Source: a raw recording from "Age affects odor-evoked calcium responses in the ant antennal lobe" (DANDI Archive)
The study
The authors use volumetric two-photon calcium imaging of the antennal lobe in living clonal raider ants (Ooceraea biroi) to ask whether odour coding differs between young, nurse-like ants (about two weeks old) and older, forager-like ants (about two months old). Ants received five general odorants, two alarm pheromones or paraffin oil solvent.

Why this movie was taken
It is one of many trials, not chosen for its content. A 61-day-old worker (clonal line B; ie1-DsRed, ObirOrco-QF2, 15xQUAS-GCaMP6s) was given 48% isopropanol, a general odorant, triggered from 2.4 to 7.4 s. GCaMP6s reports calcium in Orco-positive olfactory sensory axons in the glomeruli. Right lobe; up is lateral, right anterior, though the picture may be rotated or mirrored. Top row: mean of 4 planes, 25-70 µm deep; bottom: 4 planes, 85-130 µm. Left: fluorescence, contrast fixed per row. Right: dF/F against the first 3 volumes (dark grey no change, brighter a rise, black -25% or lower). 40 volumes, 1.21 s apart, 0-47.18 s; 0.385 µm per pixel. Only 8 of 33 planes are used, so glomeruli elsewhere are missed. Planes were aligned in x and y only; depth shifts can cause flicker or mottling, and bleaching slow dimming.

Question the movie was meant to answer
Does calcium in the sensory axons change around the isopropanol stimulus in this older ant, and if so where, when and in which direction?

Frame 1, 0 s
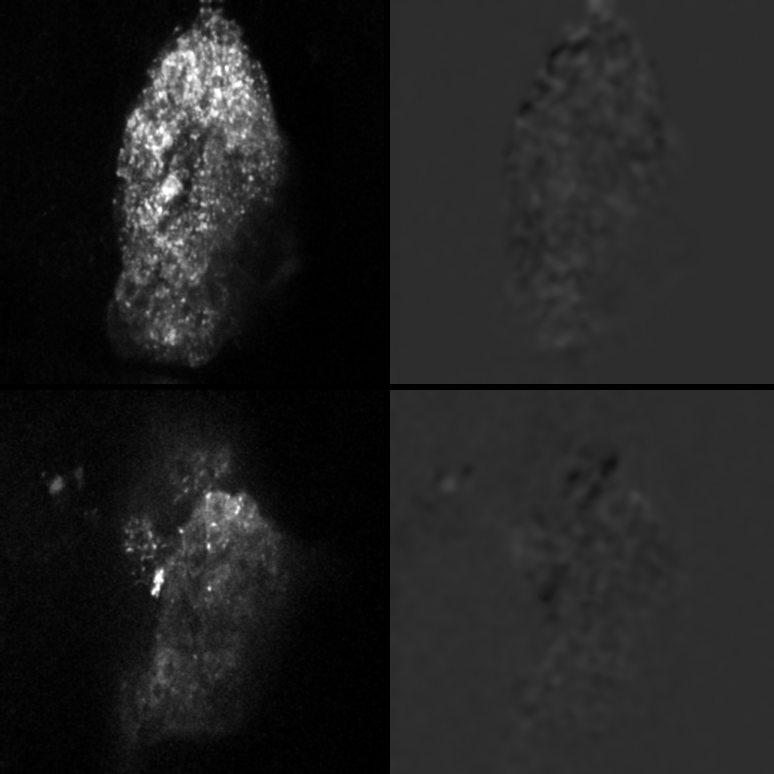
The antennal lobe is at rest, with its Orco-positive sensory axons waiting for odour. Each axon comes from a neuron in the antenna whose odorant receptor, paired with Orco, forms a cation channel. When an odorant opens it, the neuron fires, and spikes reaching its terminals let calcium in and drive transmitter release onto projection and local neurons. In ants, as in other insects, axons of neurons sharing a receptor generally converge on the same glomerulus, and clonal raider ants have about 500 glomeruli, so an odour's identity can be read from which ones light up.

GCaMP6s already outlines the shallow lobe as a dense, granular mass of axon terminals around a darker core, probably where labelled terminals are sparse. This resting glow reflects sensor abundance as well as calcium, so bright patches need not be active. The deeper planes are dimmer, at least partly from light scatter, with a few intense spots of uncertain identity.

The dF/F maps are nearly flat, with faint mottling and small dark flecks mostly along edges, as slight movement would give; this volume is also part of its own baseline. Isopropanol, due at 2.4 s, will test whether an older ant's axons answer in few glomeruli or many, and by rising or falling.

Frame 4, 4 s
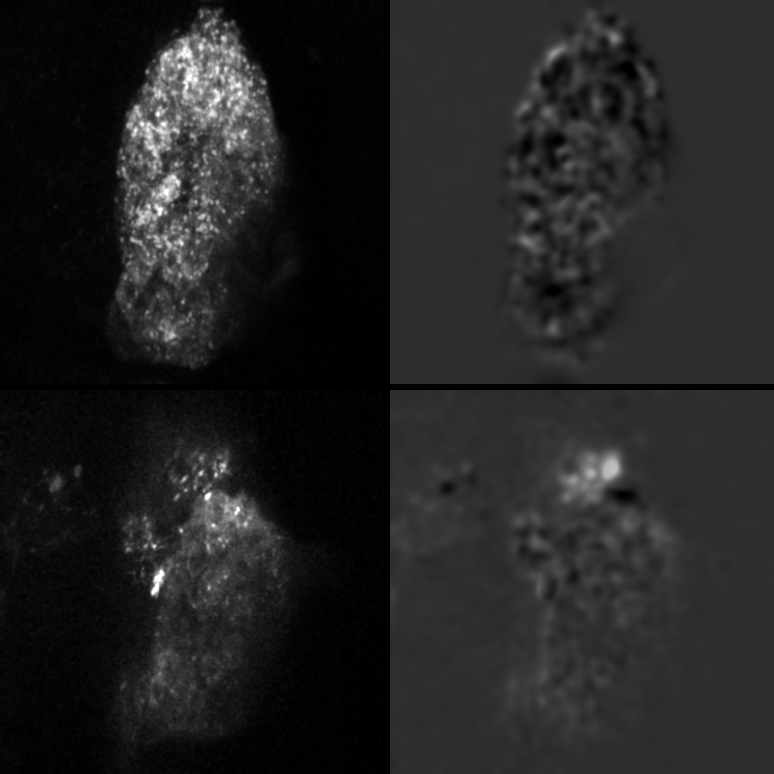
No odour response can yet be separated from movement, although isopropanol has been triggered for just over a second. The strongest candidate is a small cluster of labelled puncta beyond the lateral tip of the deep lobe. It darkened before the stimulus, was already brightening in the volume around the trigger, and is now well above baseline. If the receptors of these axons bind isopropanol, spikes invading their terminals would open calcium channels and produce a local rise like this.

The earlier dip and early upswing instead suggest tissue moving through the focal planes. So do the sharper puncta, a dark strip beside the cluster and faint fibres newly visible posterior to the lobe. The shallow terminals have become a mosaic of rises and falls at the same time, which probably reflects the same shift rather than hundreds of glomeruli being excited and suppressed. A real response should hold its place and follow the odour pulse; the cluster's later course will help tell.

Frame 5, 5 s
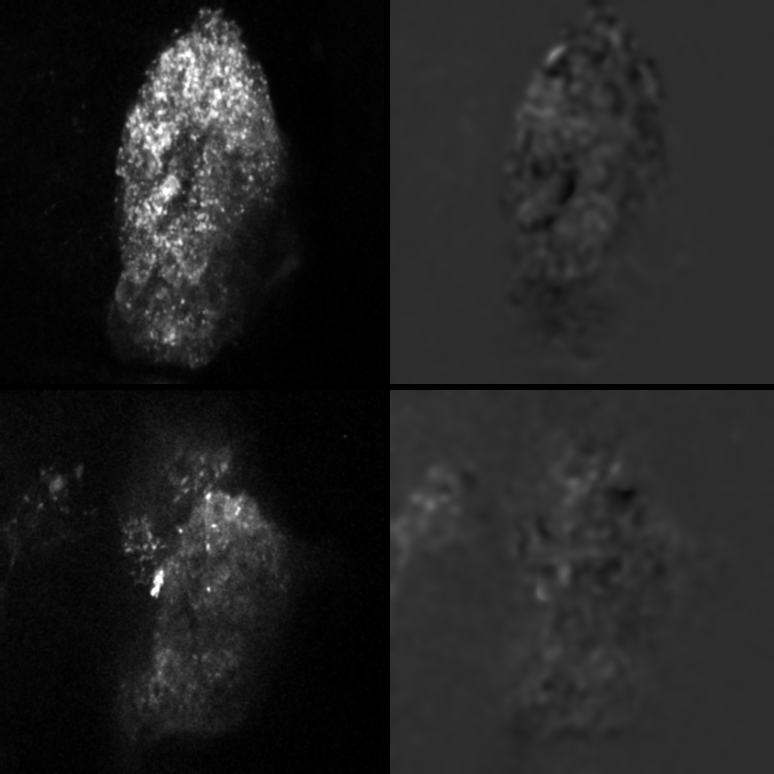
The axons show the first hint of an odour response about 2.4 s after the trigger, halfway through the isopropanol pulse. Sensory terminals in the lateral, posterior part of the shallow lobe have risen about 10-14% above baseline, while the rest of the lobe has not brightened. They were flat one volume earlier, when the shallow mosaic was strong, so the same movement does not readily produce this rise. Spikes arriving from isopropanol-sensitive neurons would let calcium in here; one volume cannot yet establish it.

The cluster beyond the lateral tip of the deep lobe has meanwhile fallen from the brightest signal to near baseline within one volume, while the odour should still be present. GCaMP6s usually loses its signal over a second or more even after calcium falls, so this collapse favours tissue moving back through focus, although a brief, rapidly adapting burst is not excluded.

The strong shallow mosaic faded at the same time, as it would if the whole lobe were settling. A dark crescent beside the bright patch near the core is probably an edge shift rather than inhibition. Posterior to the deep lobe, the separate fibres and puncta have brightened by about 10%; calcium or focus could explain this.

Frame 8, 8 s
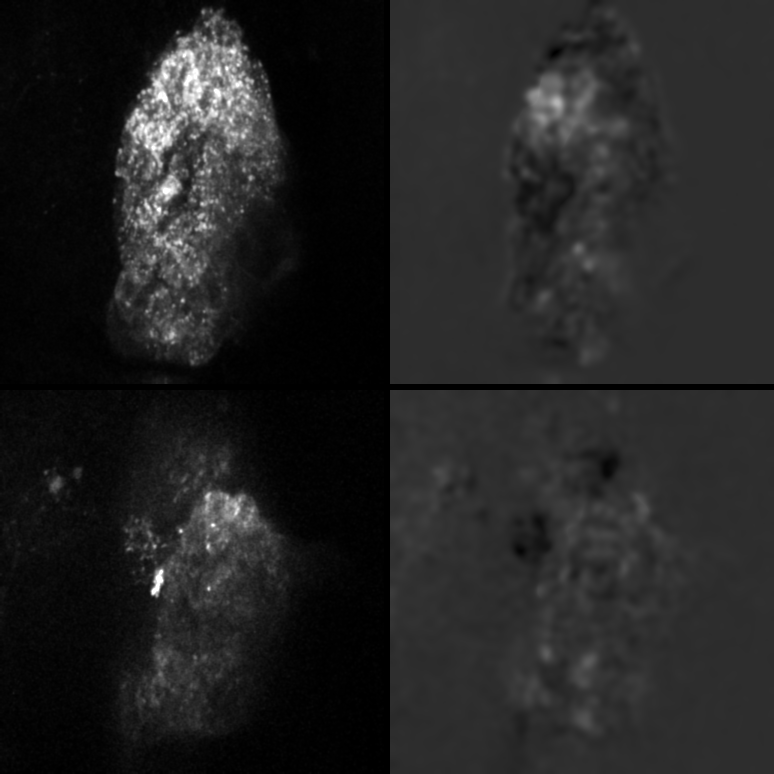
Sensory axons in the lateral, posterior part of the shallow lobe now show a clear calcium rise that follows the isopropanol pulse. It began at 5 s, about 2.4 s after the trigger, and has climbed steadily over four volumes to about 40% above baseline at 8 s, a second after the pulse ends. The terminals probably belong to several neighbouring glomeruli whose receptors bind isopropanol, so spikes are letting calcium in; a weaker rise extends anteriorly to the far side of the core and is already easing there. Odour travel and slow GCaMP6s kinetics could explain the start and late peak.

Movement is an unlikely cause: the surrounding mosaic changes from volume to volume while this patch only grows. In other trials the same terminals brightened from the same volume when this ant received isopropanol again, but not when it received ethylpyrazine, and a second ant given isopropanol brightened in a matching place.

The puncta posterior to the deep lobe dim in steps from 6 s, to about 10% below baseline, while keeping their fine pattern; a small fall in calcium, perhaps through presynaptic inhibition, or a local shift could do this. Terminals posterior to the core drop in the latest volume. Small medial rises, shallow and deep, remain too weak to call responses.

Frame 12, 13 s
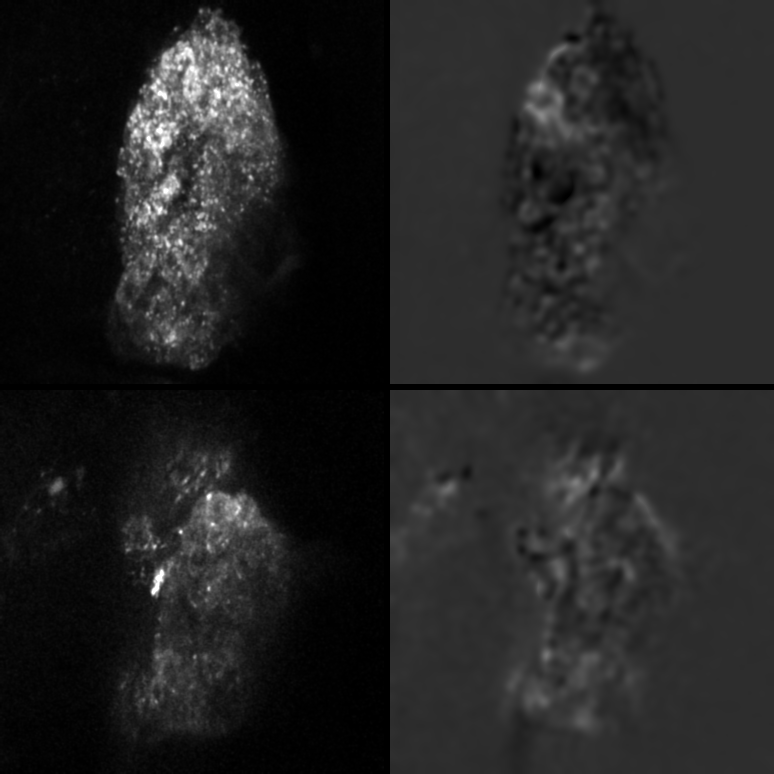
The lateral-posterior terminals are losing their calcium signal, but only in part, nearly six seconds after the pulse. Near its centre the patch has fallen from about 40% above baseline at 8 s to about 20%, while the average brightness of the rest of the lobe has changed by only a few percent. The anterior portion fades to near or below baseline first, and a compact posterior spot stays raised in every volume and resolves into a ring about 15 µm across. Neighbouring groups of terminals are therefore probably recovering at different rates. In several insects, sensory axons terminate mainly in a glomerulus's outer shell, so one responding glomerulus could look like this; a glomerulus shifted in depth could contribute.

The slow decline suggests lingering isopropanol or continued firing as well as GCaMP6s decay. In fly sensory axons most odour responses fall quickly at odour offset, yet some outlast it (PMC5960692).

Movement clearly continues: the puncta beyond the deep lobe's lateral tip rise, dip and rise again, with paired bright and dark edges. The anterior-lateral shallow terminals now sit below baseline and the area around the core stays dark; drift or bleaching explains this at least as well as inhibition. The puncta posterior to the deep lobe return to about baseline. A faint rise at the medial tip persists, unresolved.

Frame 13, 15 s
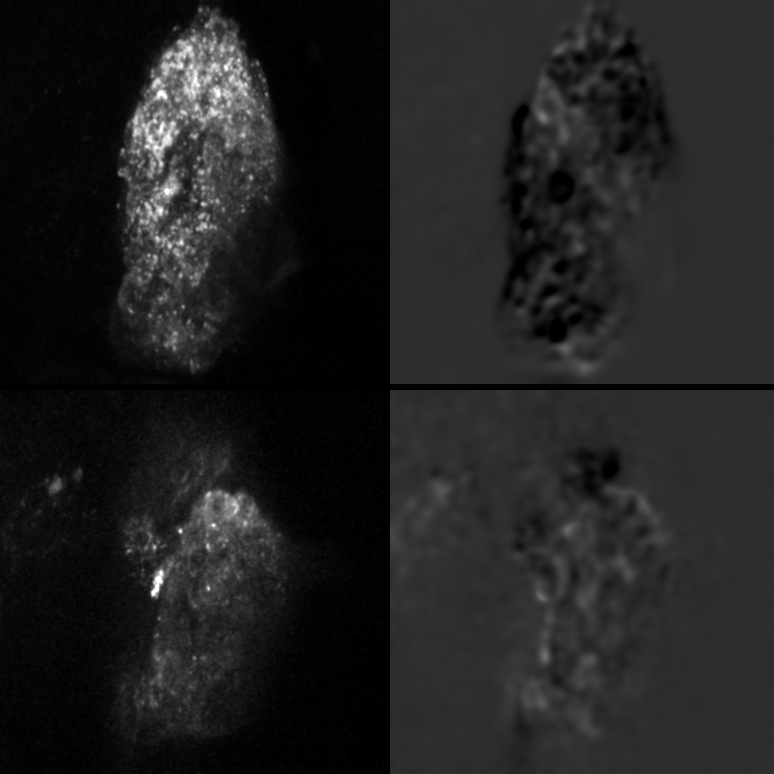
The antennal lobe appears to have shifted in depth about seven seconds after the pulse, so the calcium reading from its sensory axons is now less reliable. Labelled puncta beyond the deep lobe's lateral tip swing from above baseline to well below it and blur into faint streaks. Shallow terminals drop at the same time along the posterior margin, through the medial half and in the anterior-lateral region, while thin rims brighten around the deep lobe.

Presynaptic inhibition by local neurons can lower calcium in sensory terminals, but would not explain the blurring or the bright rims. Bleaching is too gradual for a drop this abrupt.

The lateral-posterior ring survives as a weaker, distorted outline, but it has dimmed largely along with its surroundings: it still stands 20-25% above the rest of the lobe, compared with baseline. The odour-evoked calcium has therefore not cleared within this one volume; most of the sudden loss is displacement. The medial-tip rise persists beside strongly darkened terminals and, like the dark core, may reflect displacement.

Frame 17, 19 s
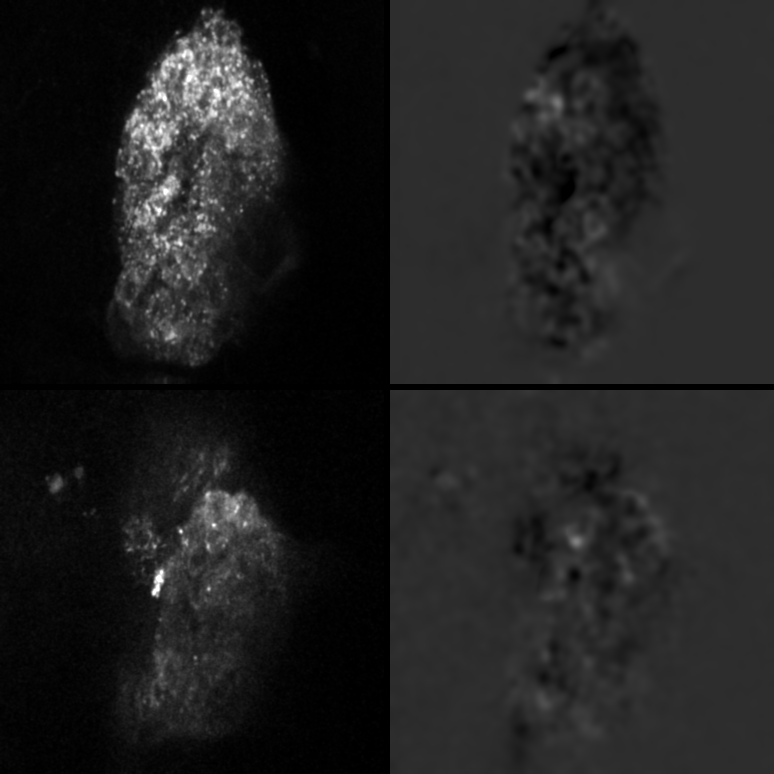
The sensory axons in the lateral-posterior shallow lobe are still returning to rest about 12 s after the pulse. Their compact patch came back within one volume of the 15 s shift as the widespread darkening around it eased, so its weakening then was mostly movement rather than calcium clearance. Near its centre it has since declined from about 15% above baseline at 16 s to about 11%, roughly a quarter of its peak, while standing about 20% above the dimming lobe around it. Slow calcium clearance in these terminals, GCaMP6s decay and some lingering isopropanol or firing could all contribute to this long tail.

The lobe probably settled at a slightly different depth. Rounded, glomerulus-like outlines sharpen across the shallow terminals, a faint ring appears anterior-medial to the core, and the dark area around the core lengthens medially. The puncta beyond the deep lobe's lateral tip recover only partly. In the deep lobe, a small new rise lies beside an equally small dark spot, suggesting a shifted structure rather than a late odour response. The medial-tip rise fades, so it gains no support as a response.

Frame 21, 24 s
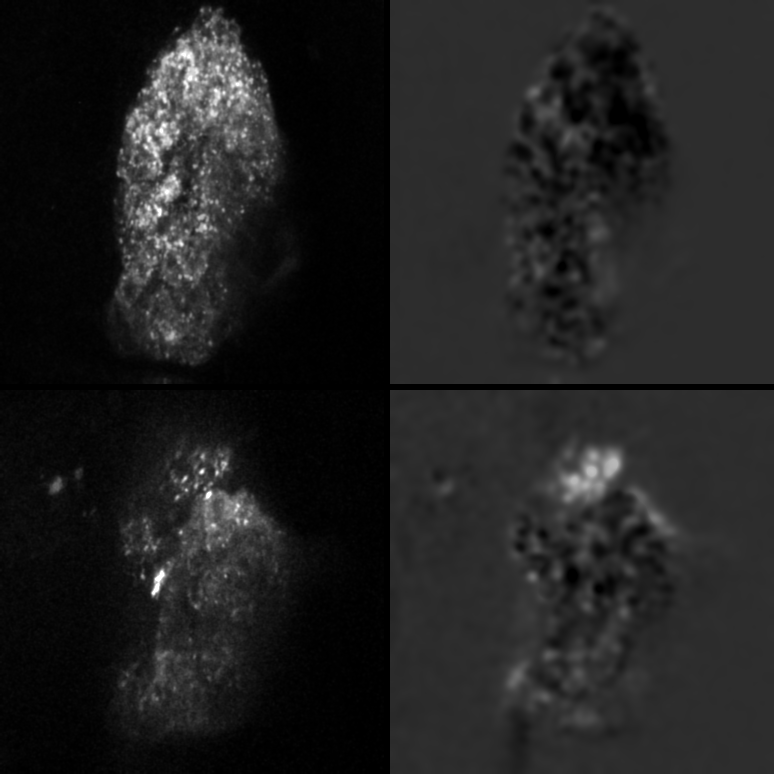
The antennal lobe probably moves abruptly again, about 17 s after the isopropanol pulse, with no sign of a delayed odour response. The labelled puncta beyond the deep lobe's lateral tip stay near or below baseline as blurred streaks until 23 s, with one slight, brief rise. Within one volume they then sharpen into separate bright spots, while the lateral half of the deep lobe breaks into dark mottling and its anterior rim brightens. Spontaneous firing could raise calcium in these processes, but would not readily explain the sharpening or the lobe-wide change. The same cluster brightened at 4 s, so that early candidate now looks much more like movement.

The lateral-posterior shallow terminals complete most of their recovery: the centre of the patch falls to a few percent above baseline by 21-23 s and to about baseline at 24 s, leaving shifting edges and weak remnants. Movement makes the last steps uneven, but overall these terminals have risen during the pulse and decayed over about 15 s, as a slow odour response would. Shallow terminals darken broadly, most strongly in the anterior-lateral region; displacement with some bleaching explains this better than inhibition so late after the odour.

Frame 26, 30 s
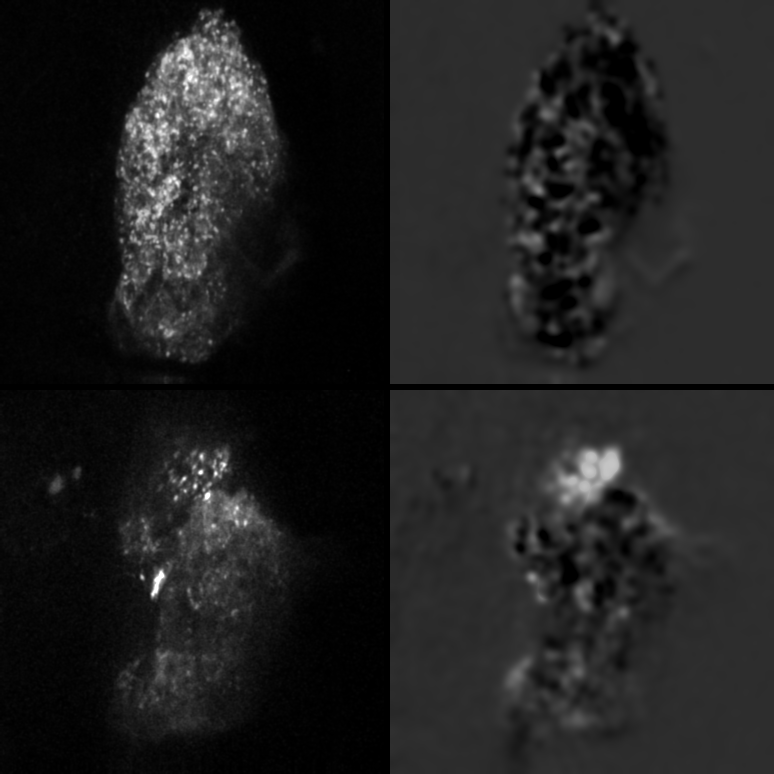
The antennal lobe probably continues to move back and forth about 18-23 s after the isopropanol pulse, and no sensory axons show a clear odour-locked response. The puncta beyond the deep lobe's lateral tip stay above baseline in every volume, dipping at 25 and 28 s and strongest at 30 s, so the shift at 24 s was lasting, not a brief jolt. Spontaneous firing could also sustain calcium there, but the puncta remain sharp and the adjoining edge of the deep lobe darkens, which fits bright processes shifted into focus.

The shallow terminals' mosaic is strong at 28 s, weak at 29 s and strong again at 30 s, with a similar pattern each time. GCaMP6s decays too slowly for calcium to explain such reversals across the lobe. A thin angular outline anterior to the medial half also comes and goes. Gut or muscle contractions may be moving the brain. The shallow and deep changes do not always match, so the motion is probably not one uniform shift. The lateral-posterior patch does not return.

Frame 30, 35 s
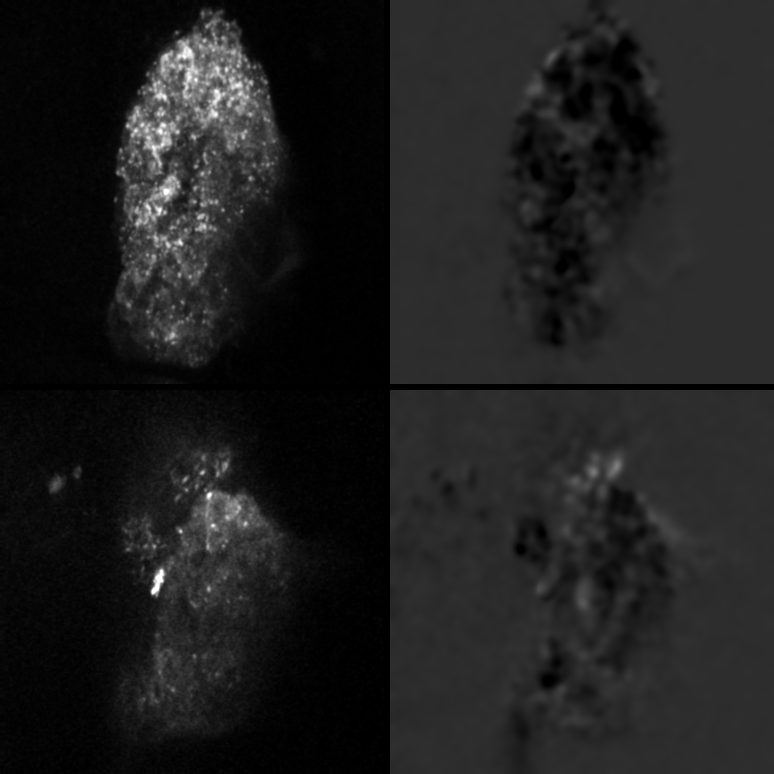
The antennal lobe probably relaxes back toward its starting depth about 28 s after the isopropanol pulse, and its sensory axons show no late odour response as it does. The shallow terminals' mosaic is strong until 31 s, weaker at 33-34 s and largely smoothed by 35 s, while the angular outline anterior to the lobe almost disappears. The puncta beyond the deep lobe's lateral tip dip at 31 s, recover at 33 s, then fall most of the way to baseline at 35 s, drawn out slightly but still distinct and about 10% above it. Shallow and deep tissue are scanned at slightly different moments within each volume, so one pulsing movement could explain why they fall out of step.

The shallow terminals remain below baseline, most strongly in the lateral and anterior-lateral parts. Bleaching plus incomplete realignment probably accounts for this, though a slow drop in resting calcium cannot be excluded. The lateral-posterior terminals keep only a faint marginal rim, and a small elongated rise within the deep lobe is too weak to count.

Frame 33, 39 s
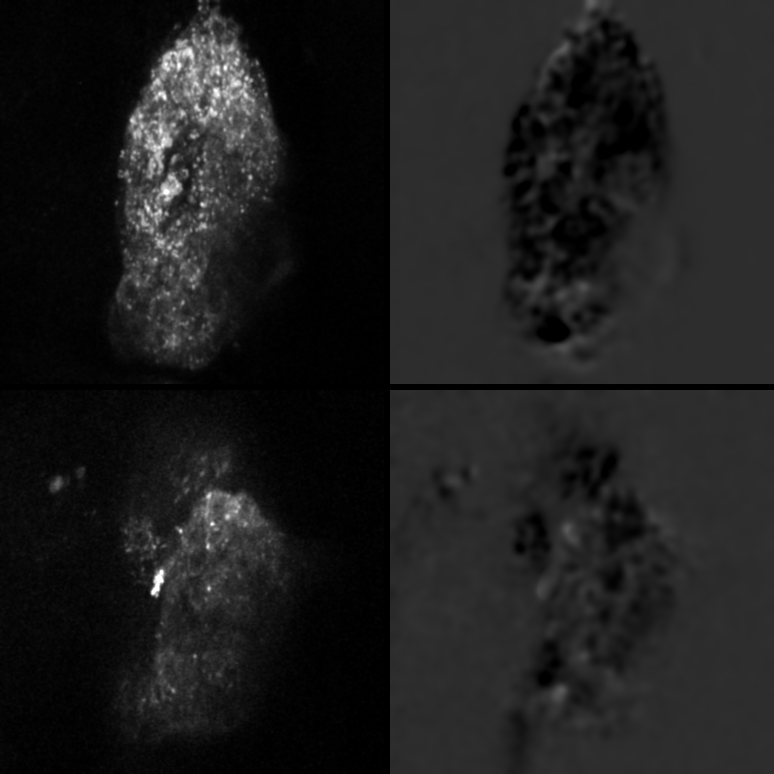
The antennal lobe probably shifts sharply in depth again, about 32 s after the isopropanol pulse, while its sensory axons still show no recognisable odour response. The puncta beyond the deep lobe's lateral tip decline to about baseline by 38 s, then blur to about 20% below it at 39 s.

At 39 s the shallow terminals darken broadly, the core opens into a dark cleft with rounded, glomerulus-like outlines, and labelled processes appear at the lateral tip. This arrangement differs from that at 19 s, so the lobe is not simply going back to that depth.

A compact group of terminals just inside the medial tip loses signal step by step, from about 20% below baseline at 35 s to nearly 40% below at 39 s. Inhibition could lower their calcium, but the same spot darkened briefly in the 15 s shift and recovered in the next volumes. That history, with the thin rise just beyond it and patchy rises on its lateral side, favours displacement. Bleaching may deepen the darkening, but is too slow for a loss this quick and local.

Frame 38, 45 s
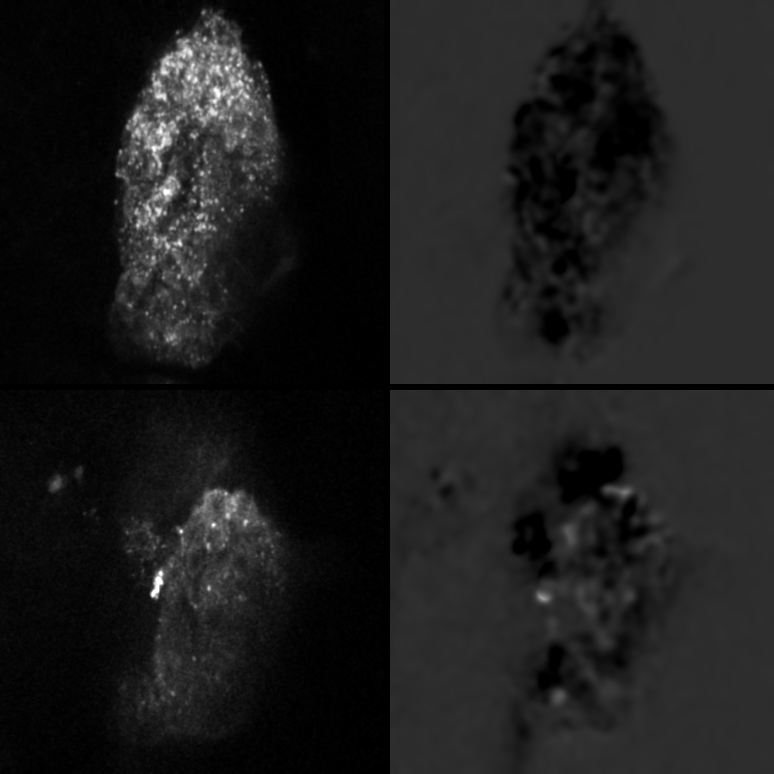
The antennal lobe probably stays displaced in depth 33-38 s after the isopropanol pulse, and its sensory axons show no late calcium response. The puncta beyond the deep lobe's lateral tip sink from 40 to 42 s to about 40% below baseline and stay there, dissolving into diffuse haze while a thin bright rim persists along the neighbouring lobe edge. Lower resting calcium would dim the puncta but would not explain their blurring or that rim. This goes well beyond the partial loss at 19 s. The puncta posterior to the deep lobe also fall, to about 30% below baseline.

The small rises near the medial end of the shallow lobe fade after 41 s, and by 45 s the core's rounded outlines are less distinct, so slower movement probably continues. A compact rise at 45 s touches the intense spot on the deep lobe's posterior edge, where a tiny shift would suffice. Broad shallow darkening probably combines displacement and bleaching. The early lateral-posterior rise remains the only convincing odour response among the sampled terminals; responses in unsampled planes remain possible.

